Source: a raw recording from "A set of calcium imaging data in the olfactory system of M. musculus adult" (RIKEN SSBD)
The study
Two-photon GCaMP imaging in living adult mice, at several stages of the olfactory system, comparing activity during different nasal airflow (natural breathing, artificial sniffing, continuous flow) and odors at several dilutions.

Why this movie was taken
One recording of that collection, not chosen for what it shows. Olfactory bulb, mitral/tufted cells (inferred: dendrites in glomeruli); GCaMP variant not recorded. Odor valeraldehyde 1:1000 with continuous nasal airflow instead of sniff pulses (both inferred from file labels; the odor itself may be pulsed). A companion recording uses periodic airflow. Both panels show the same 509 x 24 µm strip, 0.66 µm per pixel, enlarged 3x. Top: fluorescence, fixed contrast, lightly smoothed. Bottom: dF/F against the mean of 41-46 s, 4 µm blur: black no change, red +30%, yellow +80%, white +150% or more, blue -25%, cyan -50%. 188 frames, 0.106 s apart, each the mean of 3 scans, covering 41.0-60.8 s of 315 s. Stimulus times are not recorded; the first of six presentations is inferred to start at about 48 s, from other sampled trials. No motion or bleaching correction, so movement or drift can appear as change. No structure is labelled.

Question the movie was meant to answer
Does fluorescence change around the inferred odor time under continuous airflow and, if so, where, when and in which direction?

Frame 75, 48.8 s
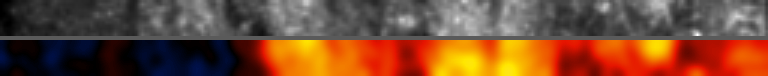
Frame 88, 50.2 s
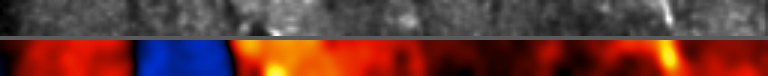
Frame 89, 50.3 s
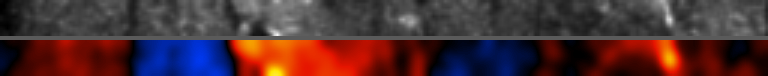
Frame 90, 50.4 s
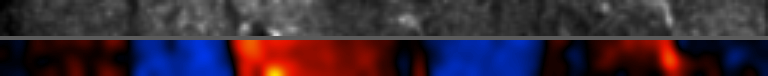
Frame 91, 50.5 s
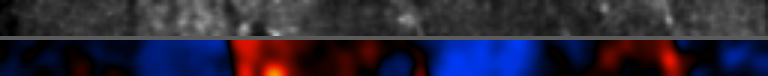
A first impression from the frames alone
Excitation, deep suppression, then about 7 s of late activity in one glomerulus-like region. Frames: calcium jumps at 48.8 s and peaks a second time. It then falls straight through baseline to about -25% by 50.7 s and recovers at 51.7 s. From 51.8 s it ramps slowly, reaches up to about +28% near 54.1 s, and fades by about 59 s, all within nearly the same borders. The note comparing the companion recording reports the same order in the same place. Inference: a late phase this slow and long is unlike a brief post-inhibitory rebound. Slow disinhibition, an odor-off response, or lingering odor after adaptation of the sensory neurons would each fit. Neighboring regions excited just as strongly do not show it, so it is specific to this glomerulus.

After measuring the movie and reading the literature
Late, airflow-timed activity in one glomerulus and neighbors
After a short odor response and about one second of silence, one patch of the mouse smell center, and more weakly three places beside it, became more active again for several seconds, and when air came in sniff-like puffs this late activity rose and fell with each puff.

One glomerulus-like region about 75 µm wide passes through three states after valeraldehyde: excited, below its resting level for over a second, then active again for several seconds. I confirmed this in the pixels. Under continuous airflow it reached +1.38, fell to -0.25 at 51.0 s and averaged +0.18 from 52.5 to 57 s, against a baseline SD of 0.026. The cause is not tested: odor-off time, odor at the nose and sensory input were not available, nor were the other five presentations.

The claim that this belongs to one glomerulus failed. Of eight odor-excited regions, four adjacent ones show the late phase, the same four in both movies; four do not. Only two of the eight (target and compact spot) have deep suppression followed by the late phase under continuous flow. Two others have the late phase with almost no suppression, and two were suppressed without it. Whether the four belong to one glomerular unit is unknown.

Artefacts are unlikely. Registration was stable, flat regions lie in the same strip, and the gray and color panels agree. Averaging three scans per frame cannot produce a region-specific event lasting seconds. A slow decline in brightness exists and affects decay estimates.

The periodic-airflow movie shows the same sequence and adds that late activity follows each sniff. In the target, sniff-locked amplitude is 1.57 times its pre-odor value (12 cycles before, 7 late), while three other airflow-responsive glomeruli are at 0.98-1.06. Amplitude follows the raised mean (r=0.93 over 14 cycles), so higher gain and indicator nonlinearity cannot be told apart.

The late phase fades faster under continuous flow in all 12 analysis choices (half-life 2.2-4.1 s against 6.5-15.4 s, one trial each). Residual odor on a sensitive receptor channel fits best, about 45%. Against it, the target was only tied for earliest response. A circuit OFF response that raises the reaction to airflow is the main rival, about 30%; the mismatch between suppression and late activity across regions counts against a simple disinhibition.

No source paper was readable. The nearest opened paper, PMC13066794, already reports seconds-long post-odor activity in mitral/tufted glomeruli, with suppression of odor-activated glomeruli. What remains new is narrow: re-activation of the same region after suppression, locked to artificial sniffs, seen in two presentations. It is a new case of a known kind. Averaging all six presentations, varying odor duration, measuring odor at the nose and imaging sensory axons would separate the causes.

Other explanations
1. Circuit OFF response or disinhibition, raising the response of these regions to ordinary airflow: about 30%. For: follows suppression in target and spot, keeps nearly the pre-odor airflow phase, OFF responses lasting seconds are printed (PMC13066794). Against: G2 and R are suppressed without a late phase; mid and the process have a late phase with almost no suppression under continuous flow. 2. Odor still being delivered, with adaptation: about 10%. Against: G2 and R sniff amplitudes return to pre-odor values by 53 s, L1 stays near baseline. 3. Prolonged sensory or glutamate drive without residual odor (PMC8059884): about 10%; not separable here. 4. Motion, focus, bleaching or display processing: about 3%. Stable registration, four flat regions in the same strip, agreement of gray and color panels and sniff locking argue against it. 5. Brief post-inhibitory rebound: about 2%, given a late phase of about 5 s or more.

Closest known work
Nearest: PMC13066794 (opened). Same: mitral/tufted dendrites in mouse glomeruli, suppression of odor-activated glomeruli after odor, activity of other glomeruli for seconds afterwards, release of inhibition proposed. Different: awake mice, 5 s odor, ON and OFF activation mostly in different glomeruli, no controlled nasal airflow. Left as new: the same region excited, suppressed, then active again (2 of 8 regions under continuous flow), with late activity locked to artificial sniffs. 
PMC8059884 (opened at passages): prolonged glutamate increases returning slowly after odor offset; biphasic excitation/suppression in 3.5% of glomerulus-odor pairs; no such three-phase sequence in the passages read. 
PMC4219419 (opened at passages): occasional off responses in mitral cells, none in tufted cells. 
PMC3578271 (opened at passages): OFF juxtaglomerular neurons timed by odor offset. 
PMC3610170 (opened at passages): sniff bursts can mimic offset responses in awake mice. 
PMC3027679 (opened at passages): continuous nasal flow abolishes the respiration-locked bulb rhythm, like the flat baseline here. 
Patterson, Lagier and Carleton 2013 (odor afterimage) is cited in PMC13066794; not found by search, not opened.

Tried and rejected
Motion, contrast change, repeated frames and saturation do not explain it. A sniff-like rhythm in the continuous movie: fitted amplitudes at most 0.025 against about 0.2 in periodic. Target responding first: not found, only tied. Late sniff phase shifting toward an odor-like phase: about 5 deg, per-cycle SD 3-4 deg, not used. One fixed half-life: rejected, since drift correction changes it. Unique three-phase glomerulus: rejected by the 4-of-8 count. Two-peaked ON response about 0.7 s apart under continuous flow: cause unknown; a pulsed odor is possible. Frame averaging (3 scans, 0.106 s) cannot create a 5 s event or a region-specific change; dF/F without offset subtraction lowers absolute values but cancels in the amplitude ratio within a region (inference).

